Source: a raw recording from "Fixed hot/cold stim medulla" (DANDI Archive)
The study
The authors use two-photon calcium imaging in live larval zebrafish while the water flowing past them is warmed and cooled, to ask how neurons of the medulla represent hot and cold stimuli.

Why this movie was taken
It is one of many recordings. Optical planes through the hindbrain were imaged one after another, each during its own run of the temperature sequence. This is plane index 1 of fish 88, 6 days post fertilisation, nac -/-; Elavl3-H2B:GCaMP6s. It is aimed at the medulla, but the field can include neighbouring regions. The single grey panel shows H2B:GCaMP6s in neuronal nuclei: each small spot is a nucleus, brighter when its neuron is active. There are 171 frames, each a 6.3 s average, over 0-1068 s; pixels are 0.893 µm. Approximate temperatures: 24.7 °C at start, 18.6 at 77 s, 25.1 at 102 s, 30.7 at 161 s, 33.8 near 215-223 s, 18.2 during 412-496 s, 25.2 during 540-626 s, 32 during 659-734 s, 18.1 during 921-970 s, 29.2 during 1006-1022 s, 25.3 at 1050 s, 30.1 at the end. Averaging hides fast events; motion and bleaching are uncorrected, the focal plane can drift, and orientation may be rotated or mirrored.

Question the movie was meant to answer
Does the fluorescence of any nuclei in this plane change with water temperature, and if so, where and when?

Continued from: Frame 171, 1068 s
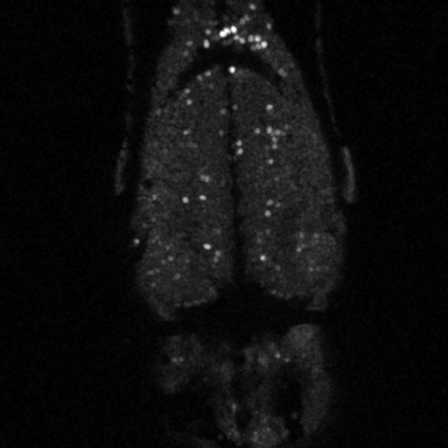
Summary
In other larval zebrafish work, sensory neurons carry skin temperature into the hindbrain, where circuits turn it into swimming commands. Spiking admits calcium, and H2B:GCaMP6s reports the part reaching the nucleus, with a delay of seconds.

Most neurons here stayed dim, while small groups took turns being active. The rostral-lateral clusters filled on all three approaches to cold (44-82, 358-415, 880-930 s), weakened partly during the holds, and emptied on rewarming (88-94, 509-521, 980-993 s). They also flared at heating (near 220 and 672 s) and faded while the water stayed hot. A midline-tip nucleus did the reverse: it went dark near 20 °C and returned near 23 °C (528, 993 s). A medial row joined late in both cold holds. Caudal neurons beyond the neuropil arch were recruited by heating (163-182, 214-226, 653-672 s) and surged again at 270-276 and 729 s, when nuclei smeared with movement.

The brain also changed depth repeatedly, partly in step with the temperature ramps, so much apparent turnover, including most from 0 to 25 s, at 735 s and at 1005-1055 s, was new cells entering focus.

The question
Yes for groups, partly for single cells. At similar depths, the rostral-lateral clusters carried roughly four times more bright signal below 20 °C than above 26 °C, and they emptied at 509-521 and 980-993 s with anatomy held steady. A neighbouring plane and a third plane of this fish, and one plane of another fish, show rostral-lateral clusters filling on the same three coolings, which makes drift in this recording an unlikely cause. The midline-tip nucleus was about four times dimmer below 19.5 °C than above 22.5 °C at similar depths, but did not grade with further warming: it was similar at 214 s (about 33 °C) and 1068 s (about 30 °C). Caudal, medial-row and rostral-lateral neurons were brighter at 214 s than at 1068 s in closely matching tissue, fitting stronger heat drive, though thermal history or movement could contribute. Unrecorded swimming and only a few ramps prevent firm assignment of most single neurons.

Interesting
1. The rostral-lateral clusters seem to hold intermixed hot and cold cells. About half of the nuclei bright in one cold hold were bright at the same positions in the next, whereas only about a fifth of those bright near the first heat peak matched a cold-hold nucleus (5-9% expected by chance). The heat response faded within about 40-100 s in steady heat; the cold response lasted through the holds. Moderate confidence for the groups, low for cells, because depth matching is imperfect. Volumetric imaging with randomised temperature steps would separate heat, cold and direction of change.

2. A medial row opposite the one-sided group joined late in two cold holds (402-459 and 905-967 s). Slow integration of cold is possible. Moderate confidence in the late joining, since medial-row signal in the neighbouring plane also rose late in cooling and lasted through the cold holds; low confidence in a fixed order, which was only partly repeated. Cold holds of varied length would show whether recruitment follows elapsed time.

3. A set of neurons near the midline on the side of the hole fired together for about 15-40 s at 31, 101, 352, 503-528 and 993 s, in both cooling and warming water, and lateral patches flared on one side at a time. Turning or eye movement could explain this better than temperature. Low to moderate confidence. Tail and eye tracking with imaging of both sides in several fish would test it.

